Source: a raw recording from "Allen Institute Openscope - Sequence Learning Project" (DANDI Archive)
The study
Head-fixed mice on a running wheel passively watch three 2 s natural movie clips (A, B, C) while two-photon microscopy images visual cortical areas. Random-order sessions come before and after training on the fixed sequence A-B-C. The project asks whether cortical neurons come to predict a learned sequence, and whether this is common to several areas.

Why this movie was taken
One of many recordings, not chosen for its content; it may be uneventful. Awake female mouse 677038 (116 days, Cux2-CreERT2;Camk2a-tTA;Ai93), random-order session, 3 earlier training sessions on record, 54 min in. V1, 265 µm deep; GCaMP6f in upper-layer excitatory neurons brightens when a cell fires. Left: fluorescence, fixed contrast. Right: dF/F against each pixel's median in this clip, 0 to +41%, smoothed more. Flickering speckle is noise. 142 frames over 59.26 s, about 0.42 s apart, each averaging 4 raw frames; 1.2 µm pixels; motion-corrected by the authors. Onsets (s): A -1.2, 4.8, 16.8, 18.8, 20.9, 22.9, 24.9, 30.9, 34.9, 40.9, 42.9, 44.9, 54.9; B 0.8, 8.8, 48.9, 52.9, 56.9; C 2.8, 6.8, 10.8, 26.9, 28.9, 38.9, 46.9, 58.9; grey 12.8, 14.8, 32.9, 36.9, 50.9. Running about 0 cm/s (1 at 48-51 s).

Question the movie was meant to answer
Which cells, if any, change brightness, when, and does this relate to the clips or grey screen?

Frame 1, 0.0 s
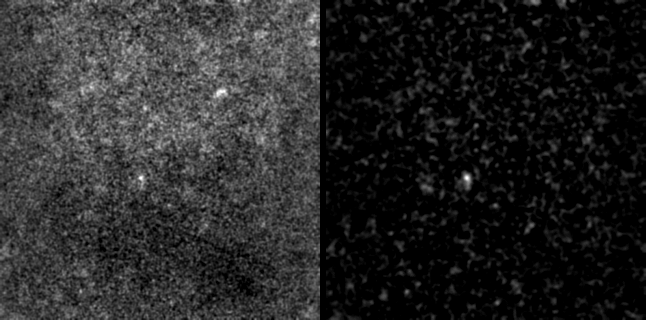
The tissue is a sheet of primary visual cortex 265 µm down, probably in deep layer 2/3 or near layer 4, where Cux2-lineage excitatory neurons receive visual drive from thalamus and from each other. When one of these cells spikes, calcium enters through voltage-gated channels and binds GCaMP6f, which brightens within tens to hundreds of milliseconds and fades over a fraction of a second to a second or so. Spiking in upper-layer cortex is typically sparse, held down by local inhibition, so a given clip is expected to recruit few cells. In this session, A, B and C come in random order, so a cell's response can be compared across clips, repeats and grey.

Clip A has been on for 1.2 s and the mouse is still. Most of the population is quiet, but one cell-sized spot near the middle of the field is well above its own median in dF/F, with a much weaker patch beside it that could be a second cell or neuropil. That neuron has probably fired recently, though one frame cannot tie it to A. Another spot is bright in raw fluorescence but not in dF/F, so it is near its usual level, perhaps from high resting calcium or strong indicator expression.

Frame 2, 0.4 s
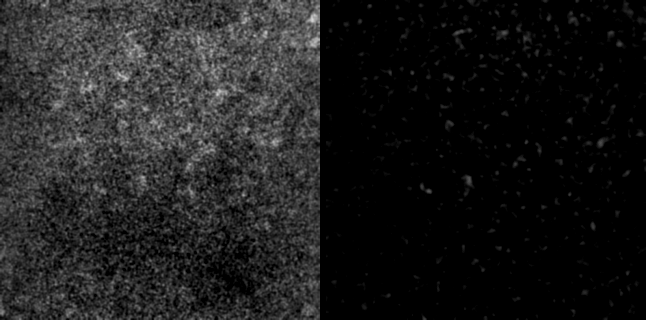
The active neuron near the middle of the field is already dimming: within 0.4 s its excess over the surrounding tissue falls by about half, and its faint neighbour fades with it. Calcium extrusion and buffering after a short burst could produce a fall this fast with GCaMP6f, and clip A is still on, so no stimulus change explains it.

The neuron looks weaker still because brightness drops over the whole field at the same moment, by the same absolute amount in the dimmest and the brightest tissue. Unrelated neurons should not all lose calcium together, and a loss of indicator signal should be larger where there is more indicator. The pattern of cells also holds, which argues against a shift in depth. An additive change such as stray light from the screen is the likelier cause, so it says little about firing. The steadily bright cell slips back to its usual level, perhaps a small calcium decline. No neuron shows a convincing new response late in clip A.

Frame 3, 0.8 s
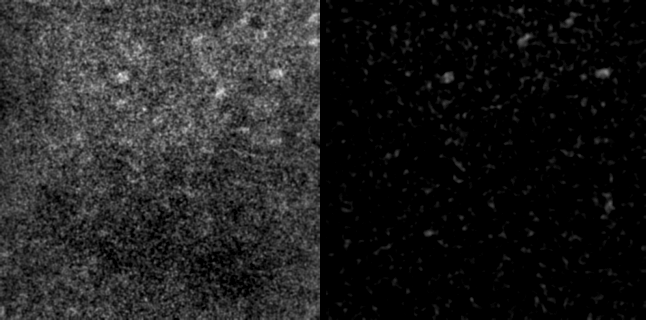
Two or three separate neurons in the upper part of the field have probably just fired, while most of the population stays quiet. Two compact, cell-sized spots rise well above their medians in dF/F, with a weaker third nearby. The one nearer the field's edge has no clear counterpart 0.4 s earlier, whereas the other already showed faintly. Scattered cells brightening together fits sparse recruitment of neurons with different tuning.

B starts at about this moment. Visual latency plus indicator rise leaves little time for a B response, though frame averaging blurs the order, so late-A or spontaneous firing is equally possible.

The middle neuron is now at baseline, about 0.8 s after it was first seen bright, which is consistent with calcium clearance. The steadily bright cell stays near its usual level, and the rest of the cell pattern is unchanged, so the new spots are better read as firing than as cells moving into focus. Persistence or decay in the next frames should help.

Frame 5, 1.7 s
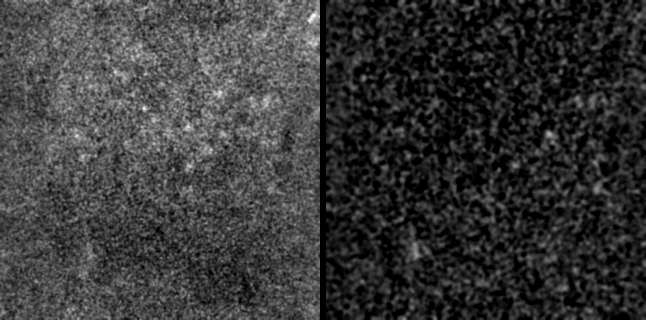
The upper-layer population shows no clear shared set of B-responsive cells in the first 0.9 s of the clip. The two neurons lit at B onset keep about half their signal 0.4 s later and are gone by 0.9 s. That orderly decay is what calcium clearance after a brief burst predicts, so they probably did fire, just too early to be B responses.

The best B candidate is a small spot toward the field's right side, which rises after B onset and persists, slightly weaker, in the next frame. By 1.7 s a more central spot and an elongated lower-left structure, perhaps a process, also brighten, but each only once.

The diffuse signal rises across the whole field after B onset and stays up. The gain is as large in the dimmest tissue as in the brightest, and it does not follow the cells. Visually driven calcium in axons and dendrites would be expected to track the density of labelled tissue, so stray screen light is the likelier source. Later B onsets should show whether it repeats.

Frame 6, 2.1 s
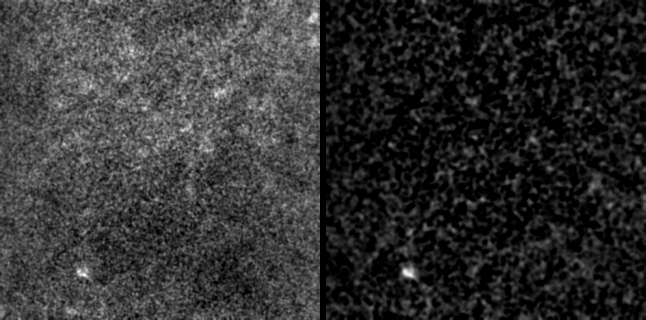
One neuron in the lower-left tissue has probably fired about 1.3 s into B. A compact, soma-sized spot appears within one frame and is the strongest dF/F signal in the field, and it also stands out in raw fluorescence. So fast a rise fits a short burst of spikes reported by GCaMP6f, while the rest of the population stays near its medians, as sparse firing predicts.

The spot lies about 30 µm from the elongated structure seen at 1.7 s, which has now nearly vanished. That structure is therefore unlikely to have included this soma; it may have been a neighbouring process, or this cell's dendrite crossing the plane.

Nothing suggests that the plane has moved, since the other cells keep their places and outlines, so firing is the better explanation for the new spot. The right-side B candidate dwindles to a diffuse trace. Recurrence at later B showings would test whether this neuron responds to B.

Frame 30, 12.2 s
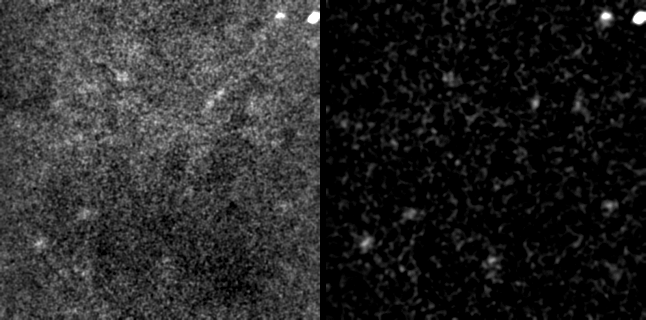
One neuron at the upper-right corner switches into long bouts of activity while most of the population stays quiet. It jumps far above its median at 2.9 s, in the frame that opens C, after only a faint rise in B. It stays there about 2 s, sinks to baseline during A, and rises again 0.8 s into the next C. It dips, then climbs about 0.9 s into B and remains bright through C to 12.2 s. The first rise is too early for a C response and the third began in B, so C is not its only drive. It is probably firing repeatedly, though clipping hides finer modulation.

The lower-left neuron fades over about a second, fires again 1.4 s into C, and returns weakly 1.3 s into the second B, so B is not its only trigger. The middle neuron, first seen bright 1.2 s into A, returns weakly 1.5 s into this A.

Two adjacent cells below the corner are bright late in B and fade by 11.3 s; they were nearly silent at that phase of the first B. The corner cell's neighbour appears about 1 s into the last C and strengthens, although the two earlier Cs gave nothing.

Field-wide brightness rises in this B just as in the first, equally in dim and bright tissue, which fits stray screen light.

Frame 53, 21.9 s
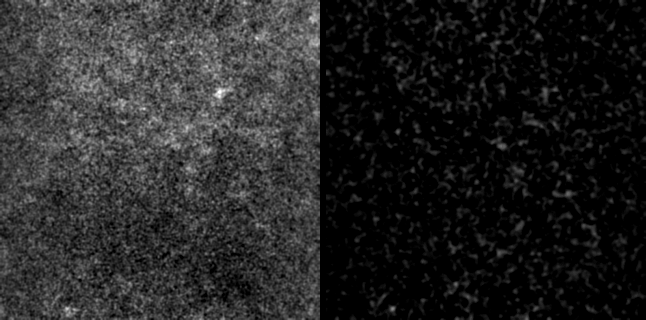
A clip-timed response emerges beside the steadily bright cell. A partner neuron, about 14 µm away, flashes 0.4-0.5 s after each of three consecutive A onsets (17.2, 19.3 and 21.4 s) and fades between them. That is time enough for retinal drive to reach V1 and calcium to rise, and it did not happen in the A at 4.8 s, so the response is repeated but not universal. The pair's apparent change of outline is these two neighbours brightening differently. A fainter cell in the upper field shows small rises at the same three moments.

Before this, the screen is grey for 4 s, and the corner neuron stays bright through most of it, decaying only from about 15.6 s. Its firing therefore needs no clip and probably reflects recurrent drive or internal state. Its neighbour fades as grey begins. Several scattered cells light at 13.0-13.4 s, just as C ends, and some decay over a second. An offset response is possible for some, but one event cannot show it. Another lower-left cell fires strongly at 15.6-16.8 s in grey and fades in A.

A cell near the pair fires once, 0.4 s into the first A. Each A opens with a brief field-wide rise, equal in dim and bright tissue, which fits stray screen light rather than neuropil calcium.

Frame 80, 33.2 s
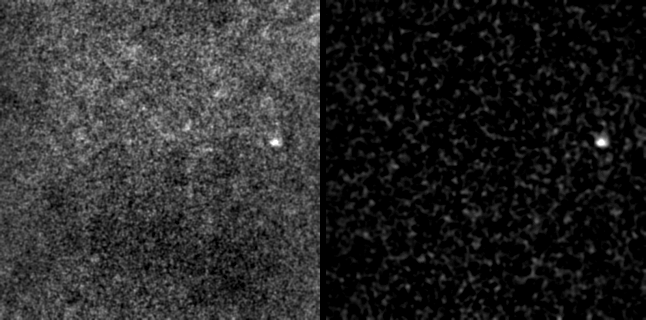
Successive neurons fire through the end of the A run, two Cs and another A, and several repeat their timing. The steadily bright cell's partner flashes again 0.6-0.7 s into the fourth and fifth As, making five in a row. The upper-field cell that rose faintly at the first three fires much more strongly in these last two, so its response grows with repetition. The steadily bright cell bursts late in the third and fifth As, the last burst fading over 1.5 s into C. The middle neuron fires about 1.5 s into two As, as it did 1.2 s into the first one seen.

A second lower-left cell, about 20 µm from the first, fires 1.7 and 1.8 s into the two Cs, a candidate late-C response, though the earlier Cs gave nothing and it lights again in A. Two central neurons fire together late in the second C, and the corner cell's neighbour lights 0.9 s into it.

In the A at 30.9 s the partner is silent. A left-side cell instead rises within 0.2 s, stays bright about 1.3 s and then clears. It was silent in the A run, so different cells carry different showings.

A right-side cell jumps up 0.3 s into grey, having brightened weakly as the A run ended. A late-A or offset response fits; the next A ending is the test.

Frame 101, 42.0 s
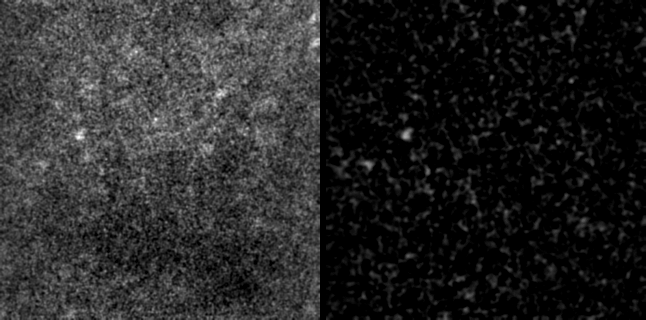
The population is at its quietest, and then single neurons fire as C gives way to A. The right-side cell decays within about a second of its burst in grey. It brightens again, more weakly, 1.7 s into the next A, just before the screen turns grey. That favours late-A drive over a response to grey, since the rise comes first.

For several seconds there is seldom more than one active cell. During C, one left-side and one central cell, the latter near the steadily bright cell, each flash for a single frame, at 39.5 and 39.9 s. A right-edge cell, weakly lit earlier in grey, becomes bright 1.9 s into C, remains so 0.3 s into A, then fades by 41.6 s. Because it rose before A began, A cannot have triggered it. The second lower-left cell shows only a faint rise at the same late-C phase.

The left-side neuron active in the A at 30.9 s jumps to the strongest signal 0.3 s into A, then fades in place over 0.8 s. That fast rise and slower decay fit a short burst followed by calcium clearance, and the timing allows a visual response. It was barely above noise at the A at 34.9 s and silent in the earlier run, so any response is not reliable. The steadily bright cell's partner gives at most a weak signal at 34.9 s and none at 40.9 s. The corner cell's neighbour does not reappear in C, which weakens it as a C candidate.

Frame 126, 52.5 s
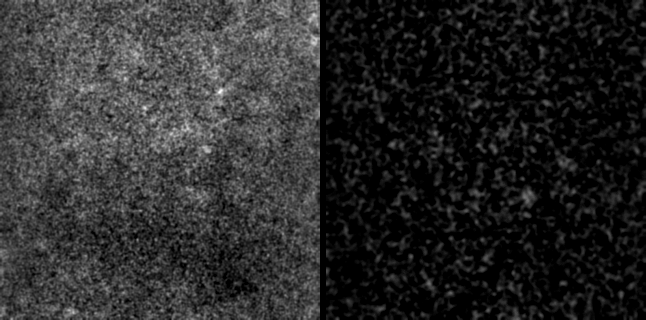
Several neurons repeat earlier timings through two As, a C and a B, then the population falls silent in grey. The left-side cell fires more weakly 0.4-0.5 s into both As. The middle neuron fires 1.2-1.3 s into each, close to its earlier A timing. The right-side cell brightens as one A ends and fires strongly 1.3-1.8 s into the last. Because what followed these late-A bouts has been A, C or grey, the end of A fits better than the next screen. A low-central cell builds over the same As, as it fired in the last A of the run.

The second lower-left cell fires 1.9 s into C, its third strong late-C event. The first lower-left neuron fires at 1.4 s in that C, then far more strongly late in B, peaking 1.5 s in with cells at the lower-left edge and lower-right corner. It has now brightened at about this phase of three Bs, the second weakly, so it prefers late B without being exclusive. The edge cell was already active in C. The strong cell decays over about 0.8 s and is gone by 51.7 s, which fits calcium clearance.

The corner cell's neighbour peaks just as grey begins, too early for an offset response, and halves within 0.4 s. No right-side burst follows this B, consistent with a link to A.

The mouse moved slightly at 48-51 s. Locomotion increases pyramidal visual responses in V1 (PMC5030095), so arousal could have helped.

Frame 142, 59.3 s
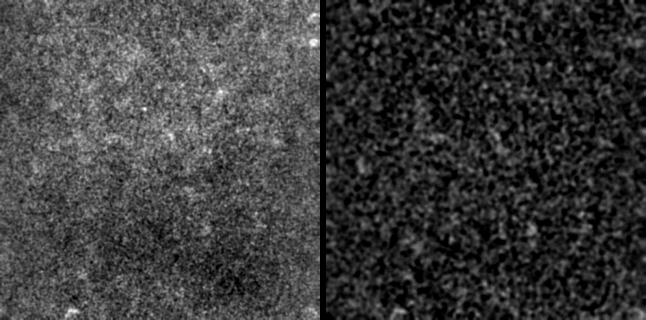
Repeating activity returns through a final B, A and B. The steadily bright cell's partner gives its strongest flash 0.6 s after the A at 54.9 s. This A follows B rather than another A, so the cell does not need a run of As, and its delay matches before. The upper-field cell and the cell near the pair rise with it. The right-side cell again brightens about 1.5 s into A.

The lower-right corner cell fires early in the first of these Bs and again 1.1 s into the last, so it has now fired in three Bs running. The first lower-left neuron is faint 1.3 s into the first B and clear 1.5 s into the last, now without running, so locomotion is not needed to explain it. Similar visual input late in the clip could drive both cells.

A different cell, at the bottom edge, lights late in the first B and stays bright through A and the last B. The edge cell active with that pair near 50 s is silent in this last B, so the group does not repeat as a trio.

An upper-right edge neuron, about 26 µm from the corner cell, rises strongly by 1.1 s into the last B and stays up. A central cell flashes at 1.5 s and is mostly gone 0.4 s later. By 0.4 s into C these signals have cleared or nearly so, and no new strong cell appears. The field-wide brightness follows its usual B and C courses, which fits stray screen light.

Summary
Upper-layer V1 neurons receive excitation from visual and recurrent inputs, and inhibition keeps most of them silent. Spikes admit calcium, GCaMP6f brightens, and clearance dims it over about a second. Here only zero to seven cells were clearly active at a time. An upper-right corner cell had long bouts from 2.9 to about 16 s, through B, C and 4 s of grey. Several other cells fired repeatedly at similar moments in the same clip, though rarely at every showing.

Cells kept their places and no depth shift was apparent. Field-wide brightness followed a stereotyped course in each clip and stayed nearly flat in grey. It changed equally in dim and bright tissue, and two other sessions of this mouse, with brighter tissue, showed a similar course for A and B. Stray screen light is therefore more likely than neuropil calcium.

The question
Yes, in part: a minority of cells are probably clip-related but unreliable. A neuron about 14 µm from the steadily bright cell flashes 0.4-0.7 s after six of the 12 A onsets within the movie (16.8, 18.8, 20.9, 22.9, 24.9 and 54.9 s), with no clear flash elsewhere. A left-side cell answers three or four others (30.9, 40.9, 42.9 and 44.9 s). A middle cell fires 1.2-1.5 s into about five As, and a right-side cell near the end of about six. A lower-left cell brightens 1.3-1.5 s into all five Bs, two of them weakly, but also in two Cs. A lower-right cell fires in the last three Bs. A second lower-left cell fires 1.7-1.9 s into three of the last four full Cs, faintly in the other, and in none of the first three. Across 76 candidate spots, 12 preferred a clip at p < 0.01, against zero to four when the clip order was rotated, so chance is unlikely to explain them all. No repeatable grey response was found. Variable single-cell responses to natural images are known in V1 (PMC7018721). One random-order minute cannot test sequence prediction.

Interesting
1. An upper-field cell responded faintly to the first three of five consecutive As and much more to the last two, while the flashing neuron did not grow steadily. This could reflect recent-history facilitation, arousal or chance. Confidence is low to moderate. Compare matched A runs with isolated As, tracking pupil.

2. The corner cell stayed bright through B, C and most of 4 s of grey, then fell silent for the rest of the minute. Persistent spiking could come from recurrent drive or internal state. I am sure of the sustained signal, not its cause. Unclipped traces with pupil and running, or electrophysiology to resolve the spikes, would help.

3. Different cells answered different showings of A: one in the run and near the end, another between. Drifting excitability, eye position or variable recruitment could explain it. Confidence is moderate for the switch, low for its cause. Test over the full session with eye tracking, asking whether A can still be decoded when individual cells drop out.

